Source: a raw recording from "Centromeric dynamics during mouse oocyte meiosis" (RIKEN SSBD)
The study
Confocal time-lapses of mouse oocytes in meiosis, made to study SUMO, the PIAS ligases that attach it to proteins, Sgo2 and PP2A at centromeres, and centromeric cohesion (what holds sister chromatids together there).

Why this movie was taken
It is one of several recordings of oocytes expressing PIAS1(dn), the dominant-negative C350S form of this SUMO ligase; other oocytes in the collection express mNeonGreen-CENP-C. Green is mNeonGreen-PIAS1(dn), so it shows the mutant protein itself and not SUMO; magenta is H2B-mCherry (chromosomes). Single fluorescence panel, no transmitted light. Each frame is a maximum projection of 10 planes 2.7 µm apart, so depth is lost. 45 frames, about 20.1 min apart, 0 to 882.5 min; 0.068 µm per pixel, 30 µm field, smaller than a whole oocyte. The stage at the first frame is not recorded. Whole-field jumps are probably the microscope re-centring. Images are smoothed, gamma 0.8, with fixed contrast per channel; a weak channel may be mostly background, and bleaching is uncorrected.

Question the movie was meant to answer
Not stated; presumably, where is PIAS1(dn) over time, and how do the chromosomes behave in an oocyte expressing it?

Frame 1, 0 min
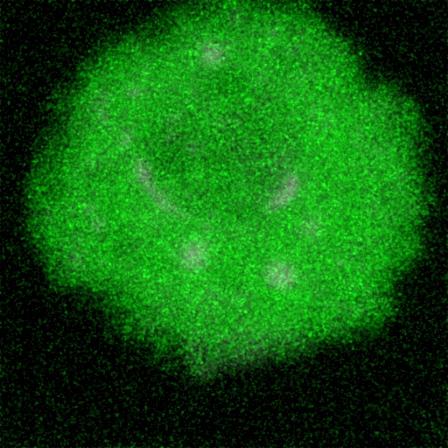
This is a fully grown mouse oocyte, probably still in prophase I, with its nucleus (the germinal vesicle) intact. mNeonGreen-PIAS1(dn) fills a compartment about 26 µm across with a fairly sharp, slightly irregular border, the right size for a germinal vesicle and far too small for the whole oocyte. The surrounding cytoplasm is nearly dark, so the mutant ligase is concentrated in the nucleus, as expected for a PIAS protein. It is dimmer over a round region about 10 µm wide, probably the nucleolus, which seems to exclude it. H2B-mCherry marks chromatin curving along parts of that rim and in several separate clumps, with no condensed bivalents or spindle arrangement yet. PIAS1(dn) shows no clear enrichment on this chromatin.

Normally, Cdk1 activation breaks down the nuclear envelope, bivalents condense and align on the meiosis I spindle, and separase cleaves cohesin along the arms. Sgo2 and PP2A protect centromeric cohesin, keeping sister chromatids together until meiosis II. PIAS1 helps attach SUMO to proteins; the C350S mutant presumably competes with the endogenous ligase for substrates or partners. The movie can show where the mutant goes once the nucleus opens and whether chromosomes congress and segregate, but not SUMO or cohesion directly.

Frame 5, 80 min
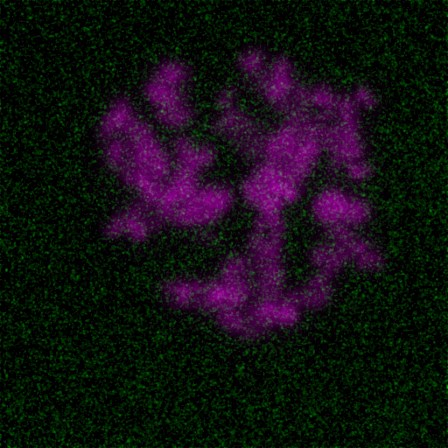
The germinal vesicle breaks down between 60 and 80 min, so the oocyte has resumed meiosis, supporting the earlier prophase I reading. Until then the nucleus retained mNeonGreen-PIAS1(dn), while its outline shifted and a deep notch formed by 60 min, probably as cytoskeletal forces indented the envelope. The dimmer nucleolar region was also less distinct by then, as expected if it was dissolving.

Within one frame interval the bright nuclear pool is gone, leaving only faint, nearly even signal. Cdk1-driven envelope breakdown would release the mutant into a cytoplasm roughly 20 times larger, so dilution could explain the loss without degradation. PIAS1(dn) forms no clear chromosomal or centromeric foci, though weak binding could hide in the noise.

H2B-mCherry now marks thick, condensed, partly overlapping chromosomes in a loose cluster about 19 µm across. They are presumably bivalents in early prometaphase, not yet aligned. PIAS1(dn) therefore has not blocked meiotic resumption or obvious condensation here.

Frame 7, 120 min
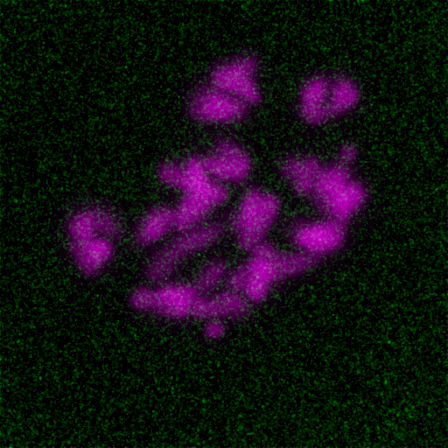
The chromosomes are continuing to condense and individualise in early prometaphase I. From 80 to 120 min the H2B-mCherry bodies become shorter, brighter and better defined, with clearer gaps between them, as expected if condensin is packing the same chromatin more tightly. Several now look two-lobed, one with a narrow central gap, which suits bivalents whose homologues are joined by chiasmata. Overlap in the projection prevents a count of the 20 expected.

The bivalents also rearrange, and one now lies well apart from the rest. The group stays about 21 to 22 µm long but narrows across from about 19 to 15 µm, with no belt forming, so this looks like reshuffling or a change of view rather than congression. In other mouse oocytes, microtubules organise into a ball before a bipolar spindle forms over several hours, and transient kinetochore attachments are common. Probably such microtubules are already moving these chromosomes, though actin or cytoplasmic flow could contribute.

mNeonGreen-PIAS1(dn) stays faint and even, with no detectable chromosomal or centromeric enrichment. The lack of alignment is normal this soon after breakdown and does not yet indicate a mutant effect.

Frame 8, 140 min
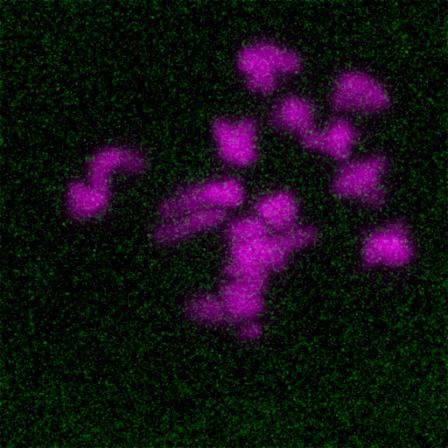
The bivalents are still in early prometaphase I, and they are spreading apart rather than congressing. The group lengthens only a little, from about 22 to 24 µm, but widens across from about 15 to 18 µm; several H2B-mCherry bodies now stand alone with wide gaps around them, and others remain crowded together in the middle. Neighbour relationships change so much in 20 min that individual chromosomes cannot be followed reliably. In other mouse oocytes, bivalents at this stage are pushed outward over the growing microtubule ball, partly by chromokinesins acting on their arms, before they gather in a belt. Similar forces probably act here, but rotation of the group would also change a projected view.

Two compact lobes are joined by a thin chromatin link, spanning roughly 5 µm overall. This could be a bivalent under tension with homologues held by a chiasma, or two overlapping chromosomes.

mNeonGreen-PIAS1(dn) remains faint, without detectable chromosomal or centromeric foci. About an hour after envelope breakdown, this disorder is still not evidence of a mutant defect.

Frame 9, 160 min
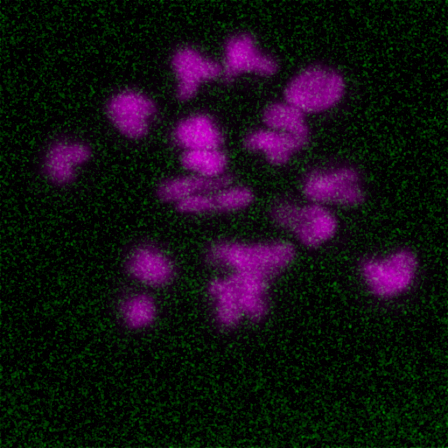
The bivalents are still dispersing in prometaphase I, with no belt or plate forming. The group now spans about 25 µm along its long axis, slightly more than before, but the clearer change is inside it: the crowded middle has loosened and many more H2B-mCherry bodies stand separately. Outward pushing along the growing microtubule ball remains a likely cause, though a change in tilt could also separate overlapping chromosomes in the projection.

The stretched pair with the thin chromatin link is no longer recognisable; a more compact, bent cluster lies nearby. If they are the same chromosomes, any tension was brief, as expected for unstable early attachments, but their identity is uncertain. Two small round bodies lie about 3 µm apart at the group's edge. They could be the homologues of one bivalent, two bivalents seen end-on, or prematurely separated univalents, so they do not show lost cohesion.

mNeonGreen-PIAS1(dn) remains faint, without chromosomal or centromeric foci. About 90 min after envelope breakdown, non-alignment is still normal.

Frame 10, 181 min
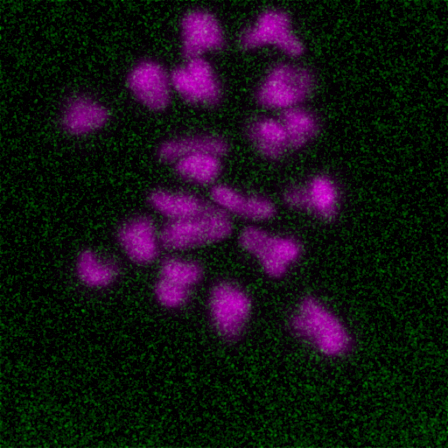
The bivalents are still being rearranged in prometaphase I, but the outward spread has stalled: the group still spans about 25 µm at its longest, while that long axis has turned and the group is narrower across its former length. Microtubule forces probably reposition the chromosomes individually, although rotation of the whole group could contribute.

The merged mass at one edge has resolved into separate bodies, and roughly 18 to 20 H2B-mCherry bodies can now be told apart. This fits 20 bivalents better than 40 separated homologues, so chiasmata are probably still holding most pairs, within the limits of the projection. If the two small bodies noted at 160 min are the neighbouring pair now about 3.5 µm apart, one bent, they look more like two bivalents than split homologues. A central body about 4 µm long has two lobes and a narrow waist, consistent with a bivalent under tension.

mNeonGreen-PIAS1(dn) remains diffuse, without chromosomal foci. Roughly two hours after envelope breakdown, the lack of a plate is still unremarkable.

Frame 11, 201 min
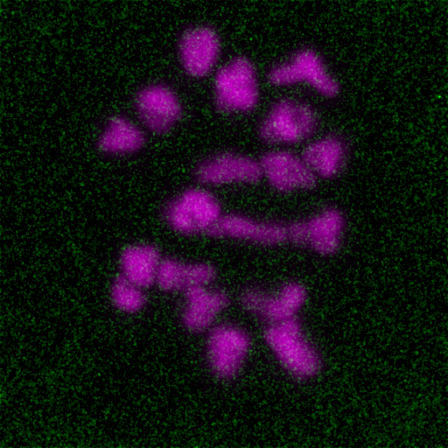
The bivalents are still in prometaphase I, but their movement is becoming more orderly. Most H2B-mCherry bodies now keep recognisable neighbours after a roughly 2 µm shift of the whole group, which could be stage or oocyte drift. Relative to that shift, outlying bivalents on both sides have moved inward: the group narrows from about 19 to 17 µm while staying about 24 to 25 µm long. This is a first hint of gathering, although tilt could contribute.

The central two-lobed body is now longer and thinner, about 5 µm, and a nearby body is also elongated in a similar direction. Kinetochore microtubules are probably pulling homologues apart against their chiasmata, but other bivalents point elsewhere, so no common spindle axis is established. The apparent bridge to a neighbouring body is probably overlap or contact, since that body already had a faint extension.

mNeonGreen-PIAS1(dn) shows no reproducible chromosomal foci.

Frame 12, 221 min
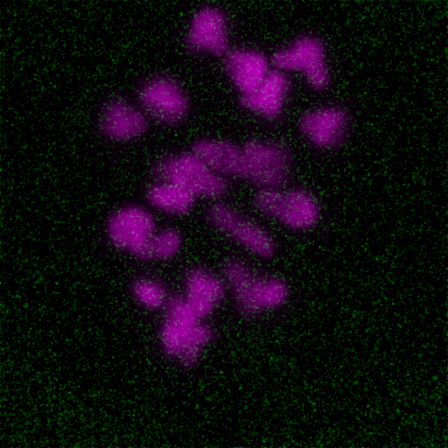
The bivalents are still being reshuffled in prometaphase I, and the hint of gathering at 201 min has not continued: after a shared drift of about 1 µm, the group still measures roughly 24 by 17 µm. Movement is uneven. Most outlying bivalents on one side keep their neighbours, although two now touch, while those in the middle and at the opposite end change partners and overlap more.

The thin central body remains about 5 µm long but has swung by roughly 30 to 40° and now has clear gaps at both ends, which supports reading its earlier bridge as contact or overlap. It is probably a bivalent whose homologues stay linked by chiasmata while microtubules reorient it. Its changing direction and the varied directions of others argue against a settled spindle axis, though tilt could contribute.

mNeonGreen-PIAS1(dn) shows no chromosomal foci. About two and a half hours after envelope breakdown, non-alignment is not yet clearly abnormal.

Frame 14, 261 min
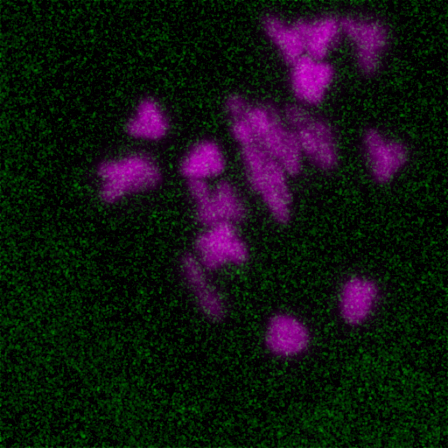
Several bivalents are now stretched in similar directions, the first sign in prometaphase I of a shared spindle axis. The thin H2B-mCherry body turns further and is about 6 µm long at 241 min. By 261 min a slender body of about 5 µm, possibly the same one, lies roughly parallel to a central bundle about 9 µm long. That bundle is probably overlapping bivalents rather than one stretched chromosome. Microtubules are probably organising into a bipolar array and pulling homologues against their chiasmata, although a change in tilt could also affect these directions.

Congression has not followed. Much of the group sits in a ring-like cluster at 241 min, then opens again by 261 min to about 23 by 21 µm, with two compact bodies isolated at one edge. Three hours after envelope breakdown, this can still be normal.

mNeonGreen-PIAS1(dn) forms no chromosomal foci. Its channel is slightly brighter away from the chromosomes, perhaps through exclusion from the spindle region, but autofluorescence could contribute.

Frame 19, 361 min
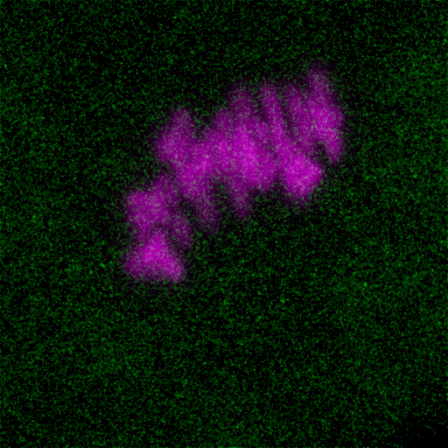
The bivalents have now congressed into a loose belt, so the oocyte is in late prometaphase I, nearing metaphase I. By 281 min many lie side by side, stretched in a common direction roughly across the group, which supports both the shared spindle axis and the reading of the central bundle as overlapping bivalents. Gathering is uneven: several remain outside the group at 301 and 321 min, most join by 341 min, and the last isolated body reaches one end of the belt by 361 min. The belt is about 18 µm long and 7 to 8 µm deep.

One outlier at 321 min is stretched to about 6 µm, so it was probably already under bipolar tension. Kinetochore pulling against intact chiasmata, with chromokinesin forces on the arms, probably drives alignment. PIAS1(dn) therefore has not prevented congression here; nearly five hours after envelope breakdown, the timing is ordinary.

mNeonGreen-PIAS1(dn) remains diffuse, without clear chromosomal foci.

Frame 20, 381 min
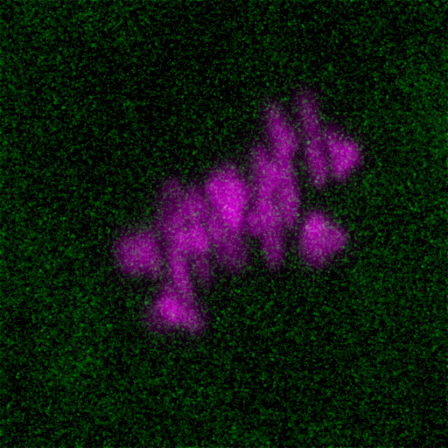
The bivalents remain under tension in late prometaphase I, but the belt has loosened rather than tightening into a metaphase plate. After a shared shift of about 3 µm, probably drift, gaps open between neighbours. A compact body at one edge of the belt, which touched the group at 361 min, now stands clear, mainly because its neighbours have moved differently. The group is still about 19 µm long.

Several H2B-mCherry bodies keep a common direction, including one slender body about 6.5 µm long, so the shared spindle axis persists. Homologues are probably still pulled against intact chiasmata while kinetochore attachments are corrected and bivalents oscillate about the equator, although spindle tilt could also open these gaps. No two chromosome sets are separating, so this is not anaphase; about five hours after envelope breakdown, imperfect alignment is not clearly a mutant effect.

mNeonGreen-PIAS1(dn) shows no chromosomal foci and remains slightly dimmer around the chromosomes, compatible with spindle exclusion.

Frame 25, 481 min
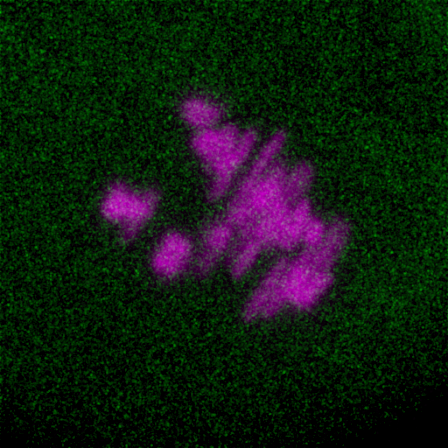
Alignment in meiosis I is mixed: a core of bivalents holds together under tension, while several compact chromosomes fail to stay with it. Stretched H2B-mCherry bodies remain side by side throughout, so a bipolar spindle probably persists. Their common direction turns roughly 40° by 481 min, probably as the spindle or oocyte rotates.

From 421 to 461 min, about four compact bodies, each near 3 µm, lie beside the core. By 481 min one overlaps it again and another touches a neighbouring mass, but two remain clearly apart. Each isolated body carries as much H2B signal as the separate bivalents had before congression, and some are visibly three- or four-lobed, so they are probably whole bivalents rather than prematurely separated univalents. Their lack of stretching suggests absent or unstable bipolar attachment, or a view along the axis joining the homologues. The oscillation proposed at 381 min therefore explains only part of the misalignment.

No two sets separate, so anaphase has not begun. Nearly seven hours after envelope breakdown this is not clearly a mutant effect: a CENP-C oocyte in the same collection also has compact, often ring-shaped bivalents around its chromosome group at this age. PIAS1(dn) still shows no chromosomal foci.

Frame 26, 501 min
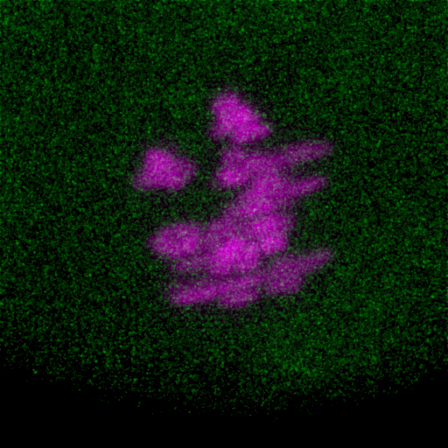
The bivalents stay in late prometaphase I, and the main event is that the whole group turns, without resolving the misalignment. The stretched bodies swing together by another 35 to 40°, and the outlying chromosomes move round in the same sense, keeping recognisable relative places. The nearby oocyte edge also tilts the same way and now lies about 5 µm from the nearest chromosomes, so rotation of the whole oocyte probably explains most of this. Spindle migration toward the cortex could contribute, but a turning oocyte would also change the projected distance.

The body nearest the core at 481 min now touches or overlaps it, while another stays apart, though closer. A third compact mass stands at one end behind a narrow gap. Several slender bodies still run parallel, so bipolar tension persists and chiasmata probably still hold many homologues together.

No two sets separate; about seven hours after envelope breakdown, anaphase I is not clearly late. mNeonGreen-PIAS1(dn) remains diffuse, without chromosomal foci.

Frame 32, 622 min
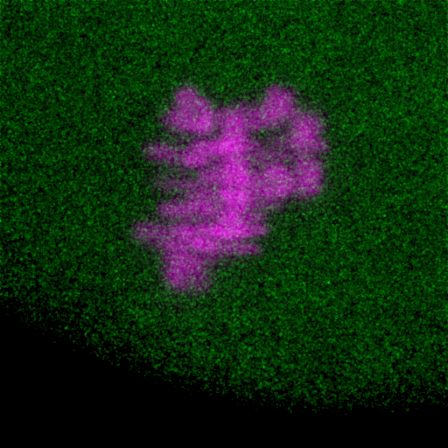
The oocyte remains in meiosis I with a persistent bipolar spindle, but alignment improves and then partly unravels again. By 521 min the outlying chromosomes have mostly rejoined the belt. From 562 min a compact body about 3 µm across stands clear on one side, and by 602 min another is separate on the opposite side.

By 622 min many slender H2B-mCherry bodies still run parallel and cross a dense central band, probably bivalents stretched across the equator and overlapping in projection. Several compact bodies, about 2 to 3 µm each, flank this core, mainly on one side. Some are lobed or cross-shaped, as whole bivalents look when poorly stretched or seen end-on, so they give no clear sign of univalents released by lost cohesion.

No two sets separate. Just over nine hours after envelope breakdown, anaphase I is late compared with two other PIAS1(dn) oocytes, which separate their chromosomes about seven to eight hours after breakdown; a CENP-C oocyte is also still undivided at this age. Checkpoint signalling from misaligned chromosomes could be delaying it.

Cytoplasmic signal rises steadily. It also rises in those two PIAS1(dn) oocytes but hardly at all with CENP-C, so continued mNeonGreen-PIAS1(dn) synthesis is likelier than changing depth alone. No chromosomal foci appear.

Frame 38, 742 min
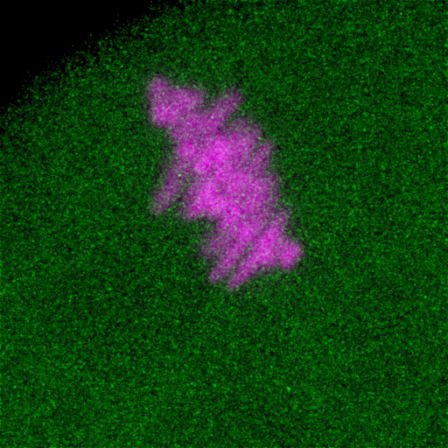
The bivalents spread out along the spindle axis and then draw back, ending in a metaphase I-like belt without entering anaphase. By 662 to 682 min the group measures about 19 to 20 by 14 µm, and several compact H2B-mCherry bodies, each near 3 µm, stand apart at one end. By 742 min nearly all have rejoined a belt about 16 µm long and 7 to 9 µm deep, crossed by parallel slender bodies, some about 6 µm long. The isolated bodies are lobed and carry as much H2B as whole bivalents, and they rejoin, which favours poorly attached or end-on bivalents over stable univalents. Part of the spread may be a change of view, because tilting a disc-shaped plate by some 25 to 30° would project about as deep.

The bivalents' common axis and the oocyte edge turn the same way by well over 90°, so the whole oocyte probably rolls, which makes such tilt likely. The axis stays closer to parallel than perpendicular to the nearby cortex.

About eleven hours after envelope breakdown, anaphase I looks late. Checkpoint signalling from poor attachments could delay separase. However, another PIAS1(dn) oocyte loosened similarly, realigned and divided by about eight hours, and a CENP-C oocyte is also undivided at this age, so the delay cannot be assigned to PIAS1(dn), which remains diffuse.

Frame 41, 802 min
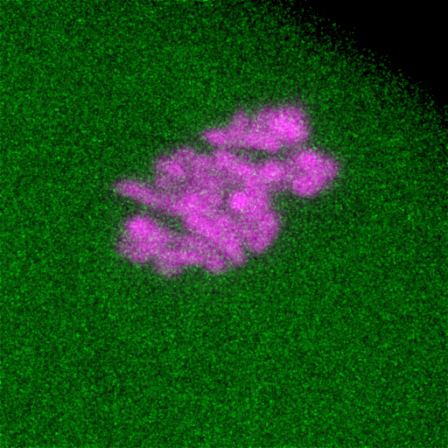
The oocyte has still not left meiosis I: its metaphase-like belt holds for another 40 min, then loosens modestly instead of leading into anaphase. At 762 and 782 min the belt is about 15 to 16 µm long and only 8 µm deep, although several compact H2B-mCherry bodies flank its cortex-facing end. By 802 min it is patchier, about 16 by 9 µm, with its cortical end set off by a narrow gap and a rounded, lobed body of about 3 µm at one side. Slender bodies remain roughly parallel, so many bivalents are probably still under tension. The loosening could reflect unstable attachments, but several bodies also look shorter and rounder, as they would if the spindle were tipping out of the viewing plane.

The stretched bodies and oocyte edge turn together by roughly 80 to 90°, so the whole-oocyte roll continues. The spindle axis stays closer to parallel than perpendicular to the cortex, and the chromosomes come no closer to it.

About twelve hours after envelope breakdown, checkpoint-delayed anaphase remains plausible, but failed separase activation could look the same. PIAS1(dn) forms no chromosomal foci.

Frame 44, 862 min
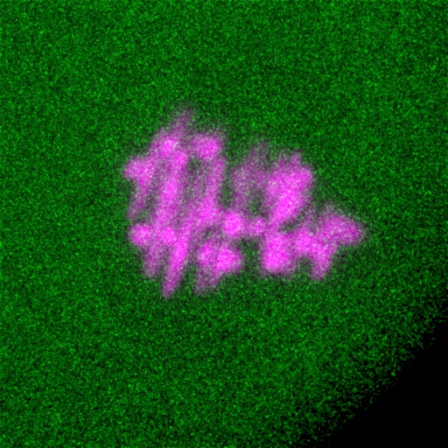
The bivalents make their cleanest metaphase I alignment yet, then spread along the spindle axis, either by loosening again or because the plate has tilted in view. The group is still patchy at 822 min. By 842 min slender H2B-mCherry bodies, many 6 to 8 µm long, lie side by side in a belt about 16 µm long. Bipolar tension against intact chiasmata probably explains this, although the spindle turning side-on would also sharpen the view.

By 862 min the group deepens along that axis from about 8 to 12 µm. Compact bodies lie towards both poles, and a gap opens at the cortex-facing end. However, long strands and small central bodies still span the equator, so no two clean sets have separated. In another oocyte expressing the same mutant, a belt splits into two sets with a clear gap within 15 min, which this group does not match. A slow or partial start to arm-cohesin cleavage cannot be excluded, but a tilt of only about 15 to 20° would also project a plate this wide to nearly this depth.

About thirteen hours after envelope breakdown, the oocyte still rolls, the chromosomes are no closer to the cortex, and PIAS1(dn) remains diffuse. The spindle axis stays oblique to the cortex, at about 30°.

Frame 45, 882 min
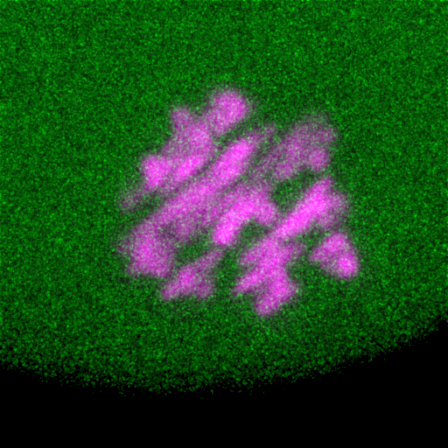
The bivalents spread still further along the spindle axis, but they do not resolve into two sets, so completed anaphase I is not seen before the recording ends. The group deepens from about 12 to 15 µm and is now nearly as deep as it is wide. H2B-mCherry bodies still cross the middle, and a compact two-lobed body stands apart near the cortex. One parallel strand of about 12 µm is probably overlapping chromosomes. In another PIAS1(dn) oocyte of this collection, homologues part with a clear gap within 15 min, so normal anaphase is unlikely 40 min after the belt. Lost alignment could explain the spread, but tilting a disc-shaped plate by about 30° would project nearly as deep; slow, uneven separation is less likely.

The stretched bodies and oocyte edge turn together by about 20 to 30°, so the roll continues. The nearest chromosomes now lie about 2.5 µm closer to the edge than 20 min before, roughly 4 to 5 µm away, through spindle migration or that roll.

mNeonGreen-PIAS1(dn) ends diffuse, without chromosomal foci. The oocyte resumed meiosis and congressed its chromosomes but did not divide. Two other PIAS1(dn) oocytes divided and at least one CENP-C oocyte did not, so this failure cannot be assigned to the mutant, and lost cohesion remains unproven.

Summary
A mouse oocyte leaves prophase I arrest when Cdk1 opens its nucleus; microtubules then align bivalents under tension until separase cuts arm cohesin. Here, mNeonGreen-PIAS1(dn) is concentrated in the germinal vesicle until envelope breakdown between 60 and 80 min, then disperses, probably by dilution into the cytoplasm. H2B-mCherry shows the chromosomes condensing and individualising by 120 min and spreading to about 26 µm by 160 min. By 181 min, roughly 18 to 20 bodies can be told apart, which fits mostly intact bivalents. Several share a stretch direction by 261 min, so a bipolar spindle is probably forming, and by 361 min they reach a loose belt. The group then repeatedly opens and tightens: compact chromosomes leave the core around 421 to 461 min, most rejoin by 521 min, the group spreads at 622 to 682 min, and a belt about 8 to 9 µm deep holds from 742 to 782 min. The cleanest belt, at 842 min, spreads along the spindle axis by 882 min. The oocyte rolls late in the recording, so part of this opening may be a tilted view. No two sets separate, so anaphase I is not completed.

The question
The movie answers the presumed question partly. PIAS1(dn) location is clear at low resolution: it is nuclear and dimmer over the probable nucleolus at 0 min, lost as a nuclear pool by 80 min, and diffuse through 882 min without chromosomal or centromeric foci, whereas CENP-C foci are plain in sister recordings. Weak binding could be hidden by noise and cytoplasmic signal. Chromosomes condense, come under apparent bipolar tension and congress (120, 261, 361, 842 min), but alignment looks unstable (481, 622, 682 min), with no completed anaphase about thirteen and a half hours after envelope breakdown. This is not a consistent effect of the mutant: two other PIAS1(dn) oocytes separate their chromosomes about seven to eight hours after breakdown, while one CENP-C oocyte stays undivided for about thirteen hours and a second, with frames missing, shows no division either. CENP-C oocytes also express a tagged protein, so they are not untreated controls, and the numbers are tiny. SUMO, Sgo2, PP2A and cohesion are not shown, and premature sister separation is not established.

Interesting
1. Bivalents form a belt several times without completing anaphase. Unstable attachments could keep the checkpoint active, although rare misaligned bivalents do not usually block meiosis I (PMC3898714). DNA damage, for example from imaging, could also do it, since it triggers a checkpoint arrest without measurable loss of bivalent tension (PMC5665484); separase activation could fail instead. The missing division is secure, its cause uncertain. Unimaged and uninjected oocytes, Mad2 imaging, a securin reporter and Mps1 inhibition could separate these.

2. The compact chromosomes beside the core (421 to 481, 662 to 682 min) are probably whole bivalents. Isolated ones carry as much H2B as the separate bivalents did before congression, and several are lobed; similar ring-shaped bodies in a CENP-C oocyte carry CENP-C foci. Confidence is moderate, because depth is lost and chromosomes differ in size. Labelled centromeres with finer z-sampling would also show whether the opening of the group is lost alignment or tilt.

3. Cytoplasmic mNeonGreen-PIAS1(dn) brightens several-fold between 160 and 842 min. The same happens in two other PIAS1(dn) oocytes but hardly with CENP-C, so continued synthesis is likelier than autofluorescence or reduced imaging depth alone, and mutant dose probably rises during meiosis. H2B-mCherry also brightens late in CENP-C oocytes, so that rise is not specific to the mutant. Photoconvertible PIAS1(dn) with a co-injected inert dye would test this.

